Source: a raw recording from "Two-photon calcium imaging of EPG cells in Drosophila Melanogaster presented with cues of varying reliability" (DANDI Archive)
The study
The authors image EPG neurons, the head-direction (compass) cells of the Drosophila central complex, in head-fixed flies walking on an air-supported ball, and ask how the reliability of cues shapes the head-direction signal and how cues are combined and learned. EPG axons tile the protocerebral bridge, a row of glomeruli in which each half maps the full circle of directions.

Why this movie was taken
It is one of many recordings under different cue conditions. Here an adult female (fly 32, 60D05/GCaMP7f) has a bright stripe and wind together, both in closed loop (moving with her own turns). GCaMP7f brightens with calcium. The bridge runs across the frame. Top: fluorescence, mean of 12 planes, so depth is lost. Bottom: rise above each pixel's 20th percentile in the clip, more smoothed; leftover brain movement can also show. 183 frames over 59.47 s, about 0.33 s apart, each averaging 3 volumes; rigid motion correction, fixed contrast. The view may be rotated or mirrored; scale not recorded. Cumulative heading on the ball: 0° at 0 s, -225 at 12 s, -133 at 13.5 s, -241 at 22.5 s, -351 at 36 s, -579 at 40.5 s, -935 at 49.5 s, -998 at 55.5 s, -966 at 58.5 s. The excerpt had the most turning of three random ones.

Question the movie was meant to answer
How is EPG activity distributed along the bridge, and does it change as the fly turns with both cues present?

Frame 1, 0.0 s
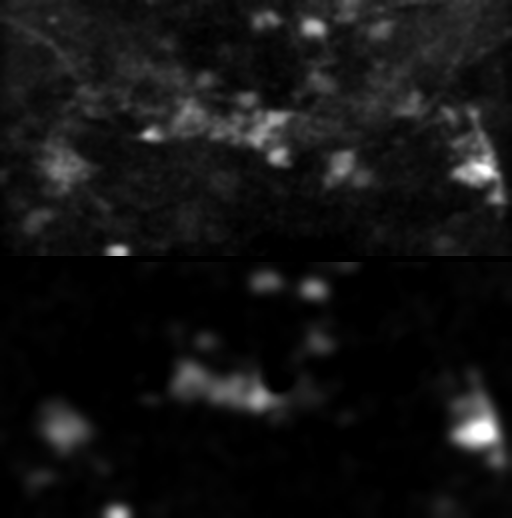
EPG neurons hold the fly's sense of direction as a localized "bump" of activity. From other work, each has dendrites in the ring-shaped ellipsoid body and sends an axon to one bridge glomerulus. Recurrent excitation and broad inhibition keep one group of neighbours active, turning signals shift the bump, and visual and wind inputs, relayed by ring neurons, anchor it to the world. Because each half of the bridge maps the full circle, one direction should appear as two matched peaks, and a peak leaving one end of a half should re-enter at its other end. With stripe and wind both following her turns, the experiment asks whether this activity stays compact and moves with heading.

At the start, calcium is raised in three places: strongly at the outer end of one half, and more moderately in the inner glomeruli and outer end of the other. This is probably one bump sitting at the wrap-around point, where innermost and outermost glomeruli represent neighbouring directions, rather than three separate headings. The intervening glomeruli are near their baseline. The round spots away from the bridge are probably cell bodies, several of them also above baseline. One frame cannot yet show whether the pattern follows her turns.

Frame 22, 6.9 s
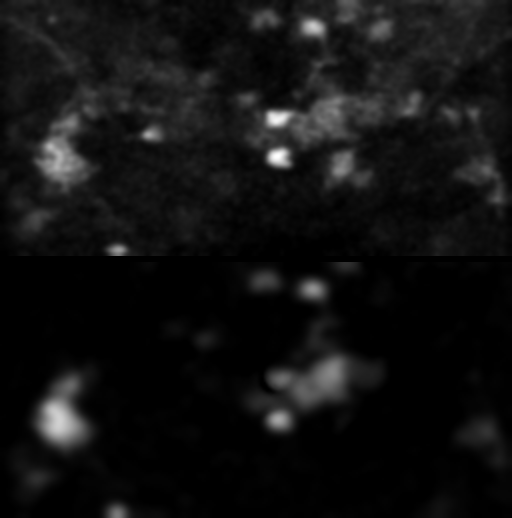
The EPG bump crosses the wrap-around point as the fly turns, and its two copies in the bridge move together. Until 4.6 s it wavers by about a glomerulus: at 2.3 s activity shifts toward the first half's outer end, and at 3.3 s it spreads outward from that half's inner glomeruli and inward from the other half's outer end, then falls back. She sways too (heading -16° at 1.5 s, +16° at 3 s), so the wavering is probably compass signal rather than noise. The larger step comes between 4.6 and 5.9 s. The first half's inner glomeruli fall toward baseline while its outer end strengthens; in the other half, the outer end fades and inner glomeruli become active. By 6.9 s both peaks have advanced slightly further in the same direction along the bridge.

This supports the one-bump reading of the first note. Probably a turn signal excited neighbouring EPG neurons on one side while inhibition silenced those left behind. Heading changes by -88° between 4.5 and 6.0 s, so the step belongs to that turn, although it covers only a little over a glomerulus, somewhat less than the turn. Two probable cell bodies near the midline also brighten, perhaps EPG neurons joining the bump.

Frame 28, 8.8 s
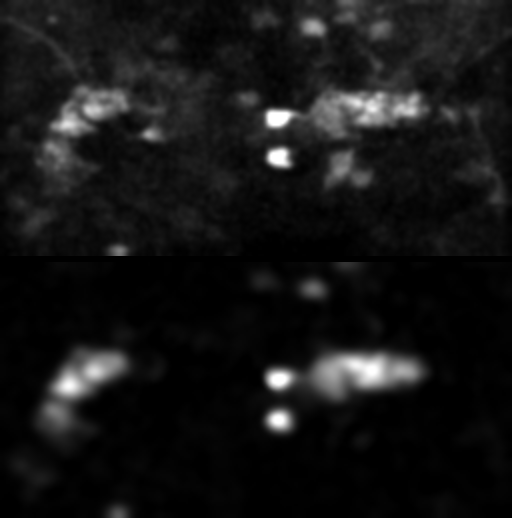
The EPG bump has cleared the wrap-around point and travels on in the same direction, so each half of the bridge now carries one main peak. In one half, the outermost glomerulus hands activity to its inner neighbours. In the other, the peak moves from the inner glomeruli toward the middle, while the weak activity at the outer end fades out. The hand-off is gradual, with most of the advance between 7.2 and 8.5 s, and the two copies keep pace, as expected if they are driven from one ring.

From other work, PEN neurons do this pushing: they combine heading with turning signals in the bridge and excite the next EPG neurons around the ring. The trailing glomeruli stay partly active, perhaps because calcium and GCaMP7f decay slowly, which would broaden a moving bump. The peak in the second half also strengthens clearly; turning may raise EPG firing, or the middle glomeruli may simply give a stronger signal. The two probable cell bodies near the midline brighten further, consistent with newly recruited EPG neurons. The advance fits a continuing turn, from -138° at 7.5 s to -180° at 9.0 s.

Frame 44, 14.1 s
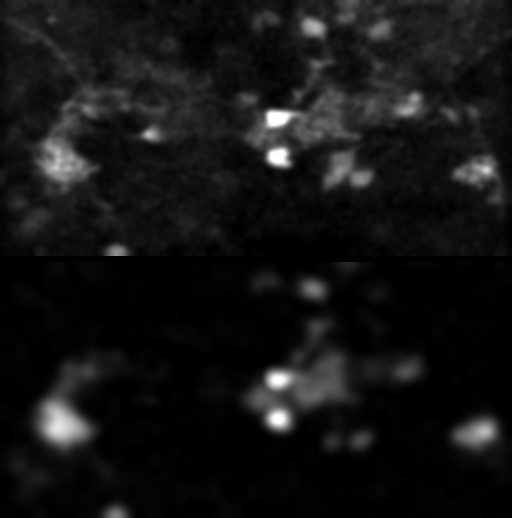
The EPG bump reverses toward the wrap-around point, following the fly's first large counter-turn. Until 11.4 s it rocks back and forth by about a glomerulus. By 12.4 s both copies reach their furthest advance, then slip back slightly by 13.1 s. Between 13.1 and 14.1 s they swing back together by a little over two glomeruli: one half's activity drops to its outer end, while the other's leaves the middle for the inner glomeruli and reappears at the outer end.

The fly turned back by 92° between 12 and 13.5 s, close to the size of the swing, so turning signals, probably through the oppositely directed PEN population, likely drove this, with stripe and wind agreeing. Weak activity left in the middle fits slow calcium and GCaMP decay.

The main peaks return not to their 0 s places but to those of about 6 s, when heading was -107°. Heading is now between -133° and -160°, so bump and heading agree to within about a glomerulus. The midline cell bodies stay too bright for the display to show any change, so they cannot test whether they follow the bump.

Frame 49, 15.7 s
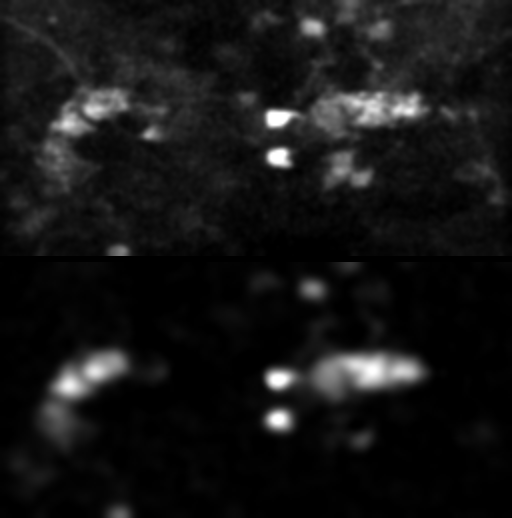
The EPG bump leaves the wrap-around point again, retracing the direction it took at 8.8 s, so the swing back was brief. It stays put until 14.4 s. The second half's outer end then fades, and from 15.0 to 15.7 s activity moves quickly from its inner glomeruli into the middle. Over the same frames, the first half's outermost glomerulus hands over to its inner neighbours, with some activity trailing behind, so the two copies remain locked.

Heading goes from -133° at 13.5 s to -160° at 15.0 s and -191° at 16.5 s, so a negative turn, like the first excursion, probably engaged the original PEN population again.

The second half's peak brightens strongly as it reaches the middle, as it did at 8.8 s, while the first half's peak changes little. A general rise in EPG firing should lift both, so these middle glomeruli probably give a stronger signal, through GCaMP level or tighter packing. The midline cell bodies remain too bright for the display to show changes.

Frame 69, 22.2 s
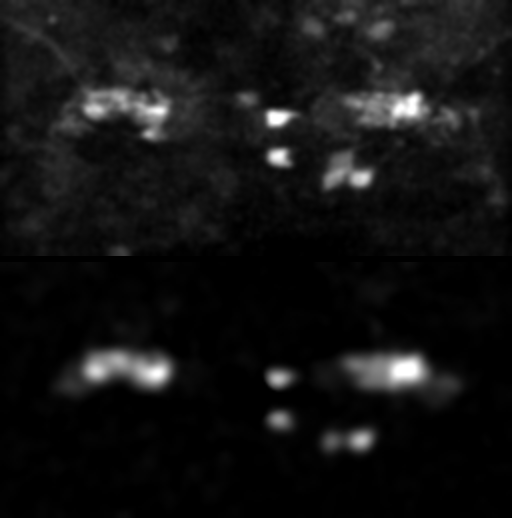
The EPG bump works its way on in the direction it took at 15.7 s, but by rocking rather than by a steady drift. It slips back toward the outer end of the first half by 16.7 s, recovers by 17.6 s and slips again by 18.3 s. It then steps forward about one and a half glomeruli by 19.3 s, falls back about a glomerulus by 20.6 s and regains the ground by 22.2 s. On each advance the first half's peak moves inward while its trailing outer glomeruli fade, and the second half's moves outward as its inner glomeruli quieten. Both leading edges brighten, so recruitment ahead and probably inhibition behind move the copies together.

The step at 18.3 to 19.3 s matches a -47° turn between 18 and 19.5 s; heading then hovers near -235°, ending at -241° at 22.5 s, so the later rocking is only partly explained by the sampled turns.

Some cell bodies now change with the bump: the two near the midline dim, as does one above the bridge, while a pair below the second half brightens. These may be EPG neurons leaving and joining the bump, though which glomeruli they supply is unknown.

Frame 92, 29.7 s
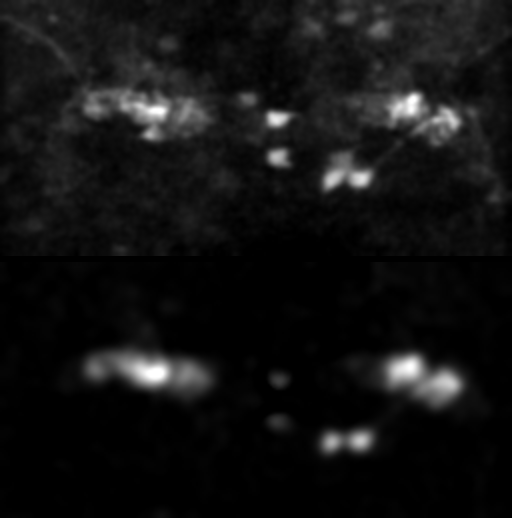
The EPG bump now rocks back and forth, with a net advance in the direction of the earlier negative turns. Both copies slip back at 23.5 s, recover by 24.8 s, slip at 25.8 s, jump furthest forward by 27.1 s, retreat at 28.4 s and are forward again at 29.7 s. The swings span roughly one to two and a half glomeruli. The first half ends with activity spreading inward, while the second half's outer glomeruli light up and its inner ones fall silent.

Because both halves move in opposition to their own midline but in step with each other, this is one ring-wide signal moving, not noise in single glomeruli. The fly is weaving: heading goes from -235° at 24 s back to -190° at 25.5 s, out to -275° at 27 s, back to -249° at 28.5 s and out to -276° at 30 s. The bump's swings match these in order and roughly in size, so opposing PEN populations probably push it alternately.

The midline cell bodies brighten on the first two retreats, barely on the third, and are dimmest at 29.7 s; the lower pair does the opposite. A fine process between that pair and the newly active outer glomeruli strengthens the case that they are EPG neurons.

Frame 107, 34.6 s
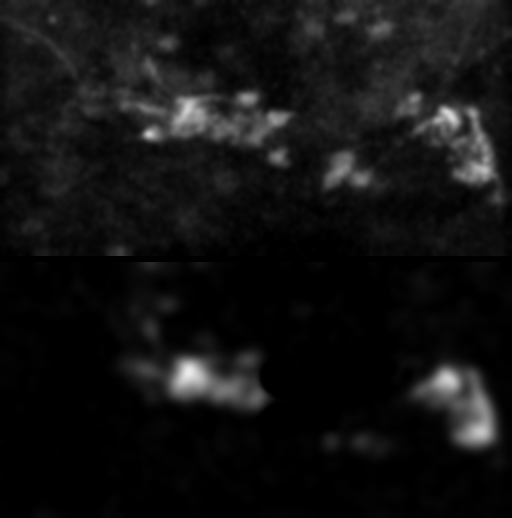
The EPG bump resumes its drift in the negative-turn direction, and its two copies move toward the ends opposite those where they started. They slip back at 30.7 s, recover by 31.4 s, step clearly forward by 32.0 s, then advance more slowly, with a pause near 34.0 s. In the first half, outer glomeruli fall quiet as activity spreads to the inner ones near the midline; in the second, the outermost glomerulus is recruited while the middle fades.

Since 14.1 s the bump has crossed roughly two-thirds of each half's map, while heading changed by -190° between 13.5 and 34.5 s, a little over half a circle. This supports approximate heading tracking with both cues present, with the bump moving somewhat further than she turned. Much of the excess arises in the step to 32.0 s, when heading changed little (-276° at 30 s, -280° at 31.5 s, -314° at 33 s).

The lower pair of cell bodies dims from 32.0 s while the outer glomeruli I linked them to at 29.7 s stay bright. They better match the fading glomerulus just inward, following it with a short lag.

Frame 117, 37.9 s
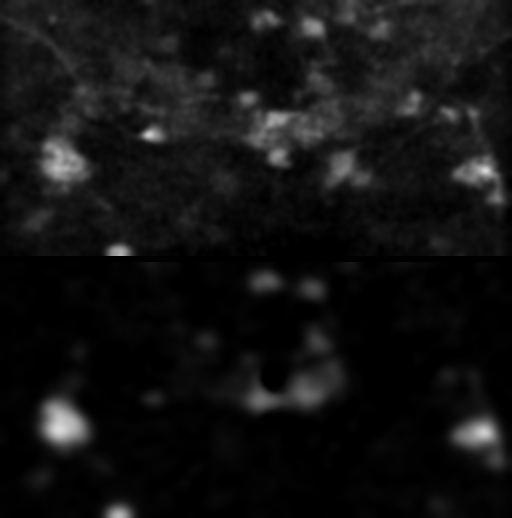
The EPG bump crosses the wrap-around point in the negative-turn direction, completing a lap of the map since it last sat there at about 14 s. It barely moves until 35.6 s, then shifts quickly. By 36.3 s the first half's middle fades toward its inner glomeruli while the second half's outermost glomerulus brightens. By 36.9 s activity re-enters at the first half's outer end, without passing back through the glomeruli between. By 37.9 s that end is strong, the second half's inner glomeruli have joined, and its outermost one is dimming.

This is the re-entry expected if both halves read one closed ring. The timing fits heading, which reaches -351° at 36 s and -579° by 40.5 s, so a fast negative turn, probably through the PEN population invoked earlier, drives the step.

Cell bodies above the bridge and one below the first half brighten as the ends are recruited, while the lower pair returns to baseline, consistent with EPG neurons joining and leaving the bump.

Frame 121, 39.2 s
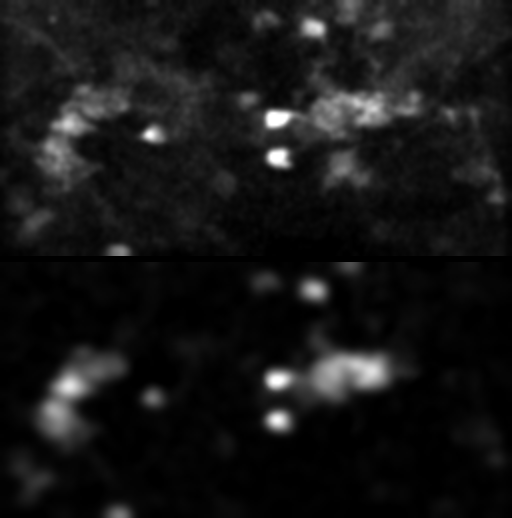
The EPG bump clears the wrap-around point and keeps moving in the negative-turn direction, starting a second lap along the route it took at 8.8 s. The second half's outermost glomerulus falls nearly silent by 38.6 s, while activity moves steadily from its inner glomeruli into the middle. The first half's outer end dims more slowly as two glomeruli inward are recruited in turn, so both copies advance by roughly one to two glomeruli. This fits the fast turn between 36 and 40.5 s, averaging about -50° per second, and PEN drive that is probably sustained rather than a single push.

The two midline cell bodies climb from dim to very bright as the second half's middle is recruited, as they did at 6.9 to 8.8 s. That recurrence strengthens the case that they are EPG neurons joining the bump, and a fine process now runs from the upper one toward the active glomeruli. One cell body above the bridge brightens while its neighbour dims, suggesting they represent different directions.

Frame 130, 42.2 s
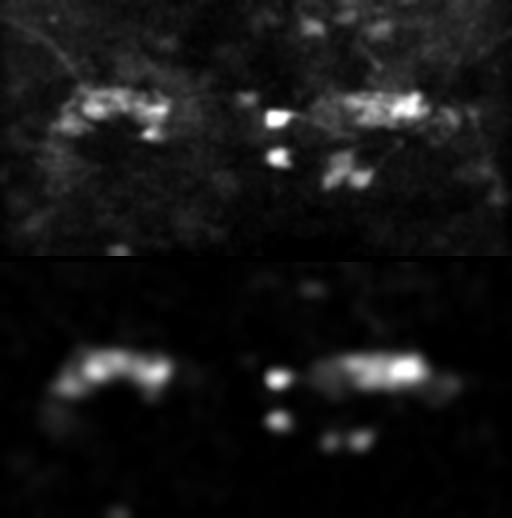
The EPG bump continues its second lap in the negative-turn direction, but in steps rather than smoothly. Both copies advance by 39.9 s, slip back slightly by 40.5 s, then jump about a glomerulus forward by 41.2 s. They waver back at 41.8 s and recover by 42.2 s. In the first half, the outer end falls nearly silent as an inner glomerulus lights up; in the second, the inner glomeruli fade as the peak strengthens farther out. Each copy still spans several glomeruli, probably partly because calcium and GCaMP decay slowly.

Heading goes from -579° at 40.5 s to -935° at 49.5 s, so renewed negative turning probably drove the jump. The brief slip could be a pause, a small counter-turn or drift.

The lower pair of cell bodies reappears at 41.2 s with the second half's newly strong glomerulus and keeps brightening, supporting the 34.6 s match. One cell body above the bridge dims as the ends fall silent, consistent with an EPG neuron leaving the bump.

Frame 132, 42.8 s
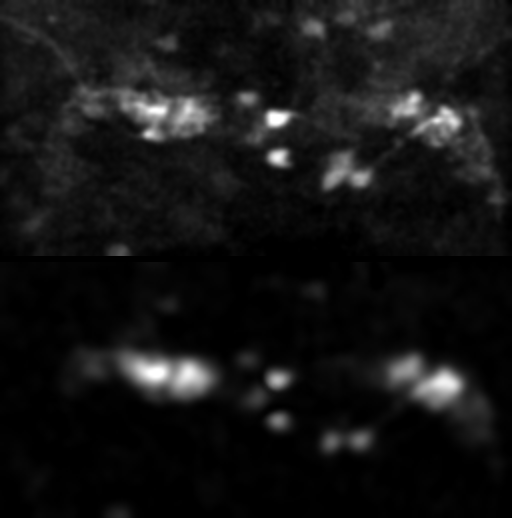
The EPG bump surges on in the negative-turn direction by roughly one to two glomeruli, and both copies narrow. In the first half, the outer glomeruli fade while an inner one nearer the midline lights up. In the second, the inner and middle glomeruli go nearly silent as the next outer one rises to become the peak and the outermost begins to glow. Much of the hand-off occurs by 42.5 s.

The bump covers about 80° in 0.65 s, while heading changes only -41° between 42.0 and 43.5 s, so this leap outruns the sampled turn. It had lagged during the fast turn of 36 to 40.5 s, moving less than she did, so it is probably catching up; cue input pulling it back into register could do this, though nothing here reports that input. A similar leap crossed the same glomeruli near 32.0 s and left equally narrow peaks without fast turning, so the narrowing belongs to this part of the map.

Trailing glomeruli lose most of their signal within 0.7 s, so slow GCaMP decay alone poorly explains long-lasting broad peaks. The midline cell bodies dim less, perhaps because somatic calcium clears more slowly.

A fine process now visibly joins the lower pair to the newly active outer glomerulus, so my 34.6 s match was too exclusive: the pair may supply adjacent glomeruli.

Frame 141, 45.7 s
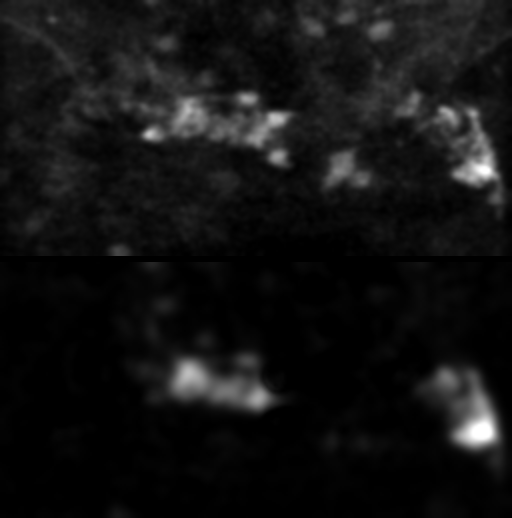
The EPG bump reaches the brink of the wrap-around point again, nearly completing its second lap in the negative-turn direction. It holds until 43.1 s; by 43.8 s the trailing glomeruli of both copies fade as the next ones rise. From 44.4 to 45.1 s the bump nearly pauses, with the second half's activity shared between its two outer glomeruli. By 45.7 s the outermost glomerulus takes over and its neighbour drops, while the first half's activity spreads to the innermost glomeruli. The first half's outer end has not yet re-entered. The fly turns throughout, about -22° per second from 43.5 to 45.0 s and -37° per second to 46.5 s, so PEN drive was probably continuous. The small steps may reflect turning too brief for the heading samples, or the unequal hand-off from one glomerulus to the next.

The midline cell bodies fall toward baseline, as expected for EPG neurons left behind. The lower pair dims by 44.4 s while the outer glomerulus I linked it to at 42.8 s stays bright, so its timing again favours the glomerulus just inward, despite the visible process.

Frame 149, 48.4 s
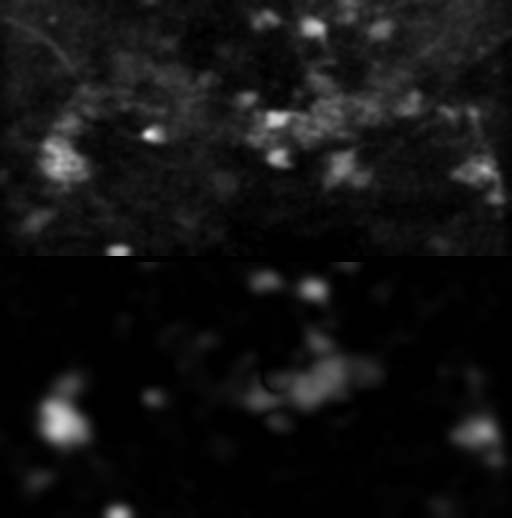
The EPG bump crosses the wrap-around point and completes its second lap in the negative-turn direction, in two quick steps separated by a slower phase. Between 46.1 and 46.7 s, the first half's middle collapses and activity re-enters at its outer end, while its innermost glomeruli stay active. That end then strengthens gradually until 48.0 s. By 48.4 s it brightens again and recruits its inward neighbour, the second half's inner glomeruli light up, and its outermost one dims.

The first half's outer end and the second half's innermost glomerulus rise together, and the first half's innermost and the second half's outermost fade nearly together. These are counterparts in the two maps, so the halves wrap around in step; from other work, corresponding EPG neurons differ by only 22.5° (PMC9477501). The last step coincides with faster turning, -130° between 48.0 and 49.5 s, so PEN drive probably rises.

The pattern matches 37.9 s, one lap earlier. Heading changed by -361° between 37.5 and 48.0 s, so one lap of the bump corresponds to one full turn of the fly.

Two cell bodies above the bridge and one below the first half brighten again, strengthening their identification as EPG neurons recruited near the wrap-around point.

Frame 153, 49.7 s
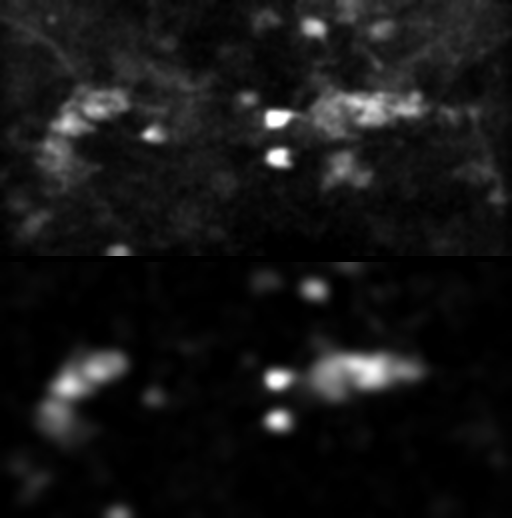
The EPG bump clears the wrap-around point and starts a third lap in the negative-turn direction, this time advancing without a visible pause. The second half's outermost glomerulus fades first, nearly silent by 49.0 s, while its peak shifts from the inner glomeruli into the middle and brightens. The first half's outer end dims more slowly as two glomeruli inward are recruited in turn. Advancing roughly two glomeruli in 1.3 s probably reflects sustained PEN drive during a fast turn: heading changes by -130° between 48.0 and 49.5 s, the fastest stretch of the clip so far, and the bump again covers somewhat less than she turns.

Heading changes -356° between 40.5 and 49.5 s, almost exactly one circle, and the bump is again near where it was around 39 to 40.5 s, so the link between heading and bump position has held over a full lap.

The midline cell bodies brighten with the second half's middle for a third time, and a fine process again runs from the upper one toward it. Above the bridge, one cell body dims while its neighbour stays bright, as expected for EPG neurons with different preferred directions.

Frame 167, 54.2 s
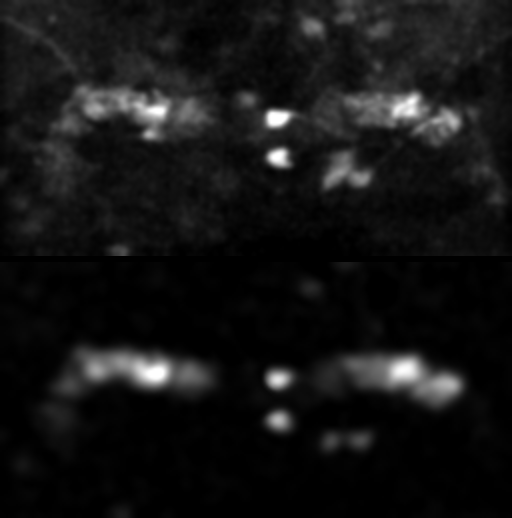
The EPG bump parks for about four seconds, weakens, then leaps forward in the negative-turn direction. After a slight advance by 50.0 s, both copies dim by 52.0 s and slip back a little. They edge forward by 53.6 s, then jump roughly two glomeruli by 54.2 s. The first half's outer end falls nearly silent as glomeruli toward the midline light up; in the second, the inner glomeruli fade and the next outer one is recruited.

Heading changes only -18° from 49.5 to 52.5 s, so she was turning very little, and then -41° by 54.0 s, which probably revived PEN drive. The leap, about 90°, is larger than this turn, so the bump partly makes up ground lost in the fast turn and the hold. The same glomeruli are about a fifth dimmer while the bump is parked than on earlier visits, so local signal strength, which I favoured at 15.7 s, cannot explain all brightness changes. From other work, EPG bump amplitude rises with turning speed (PMC5440168), but heading was equally still from 16.5 to 18.0 s without such dimming, so walking or arousal may matter too; neither is reported here.

Cell bodies above the bridge and below the first half dim during the hold, consistent with slow somatic calcium decay. The lower pair reappears with the jump.

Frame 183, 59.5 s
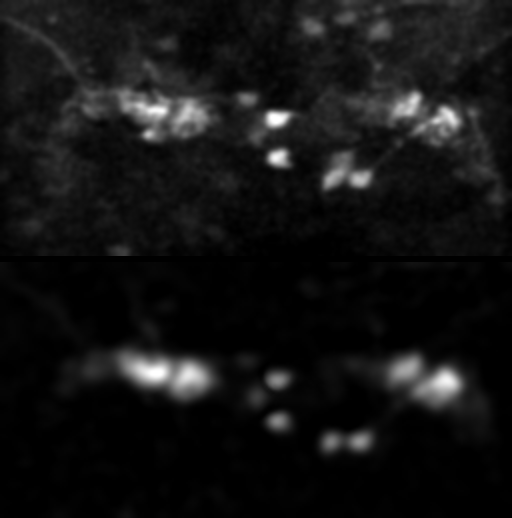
The EPG bump swings back, then rushes forward again, ending the clip in much the place it reached at 55.2 s. Both copies continue their earlier advance until 55.5 s. By 57.2 s they have retreated roughly two and a half glomeruli: the first half's activity drops to its outer end, while the second half's outer glomerulus fades and its inner ones return. They recover by about a glomerulus by 57.8 s and slip again by 58.5 s, then leap by 59.5 s, silencing the trailing glomeruli.

The retreat follows a real counter-turn: heading goes from -998° at 55.5 s to -910° at 57.0 s, +88°, about the size of the bump's swing, so the opposing PEN population probably drove it. She then turns -56° by 58.5 s, in step with the partial recovery. No heading is given for the final leap of about 100°, which suggests a fast negative turn.

The lower pair now separates: one cell body dims by 58.5 s after the outer glomerulus fades, while its partner stays bright with the glomerulus just inward. This supports my 42.8 s suggestion that they supply adjacent glomeruli.

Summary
EPG neurons hold heading as one activity bump on a ring, which each half of the bridge copies once. From other work, PEN neurons push the bump during turns, inhibition silences trailing cells, and visual and wind inputs anchor it; none of these inputs was imaged. The bump began at the wrap-around point, where outer and innermost glomeruli are active together (0 s). It moved off by 5.9–8.8 s in a negative turn, swung back at 14.1 s during a +92° turn, then left again by 15.7 s. It rocked forward as she wove until about 35.6 s, crossed the wrap-around point at 36–38 s in a fast negative turn, and completed another lap by 48.4 s. It parked and dimmed around 50–53.6 s when heading changed little, leapt at 54.2 s, retreated by 57.2 s in a +88° turn and rushed forward again by 59.5 s. The two copies stayed in step throughout, including at wrap-around. Several probable EPG cell bodies brightened and dimmed with particular glomeruli.

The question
The movie answers both parts clearly. Activity forms one peak per half (15.7, 59.5 s), or splits between inner and outer glomeruli at wrap-around (0, 37.9 s). It moves along both halves together and follows her turns: in all 29 of the 1.5 s steps in which she turned by 15° or more, the bump moved the matching way, about 0.25 s later (step correlation 0.91). From 14 to 58.5 s bump and heading both covered about 2.3 circles. Tracking is loose over seconds: the bump lags in fast turns (36–40.5, 48–49.5 s) and later leaps further than she turns (42.8, 54.2 s), so its offset from heading wanders by roughly half to two glomeruli and returns. One clip cannot separate stripe from wind. In a wind-only clip of the same fly the bump followed turns more loosely (20 of 27 steps), but she turned far less there.

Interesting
1. The two maps wrap at corresponding, not mirror-image, glomeruli. The outer end of the first half lights up with the innermost glomerulus of the second, while the two outer ends are unrelated. The copies keep a nearly constant offset of about 20°, close to the 22.5° expected from EPG wiring (PMC9477501). Fairly sure; test by fitting each half's phase over many laps in both turning directions.

2. The bump falls behind in fast turns and catches up when it reaches the glomeruli crossed at 32.0, 42.8 and 54.2 s. Cue input may correct an under-driven integrator, or the glomeruli may be unequally spaced in direction. Unsure which; test with fast turns in darkness and at different starting offsets.

3. The bump weakens by about a fifth while parked (52.0 s), in the same glomeruli. Equally still heading at 16.5–18 s brought no dimming, so turning alone does not set it; walking or arousal may, and a small focus change is not fully excluded. Its width follows map position rather than turning speed. Moderately sure of the dimming; test by regressing amplitude on turning and walking speed across cue conditions.

4. Cell bodies follow particular glomeruli, sometimes dimming later, and two neighbours separate near 58.5 s. They may be EPG neurons supplying adjacent glomeruli, with slower somatic calcium. Fairly sure of identity, less of the wiring; test with single-cell photoactivation or sparse labelling during imaging.

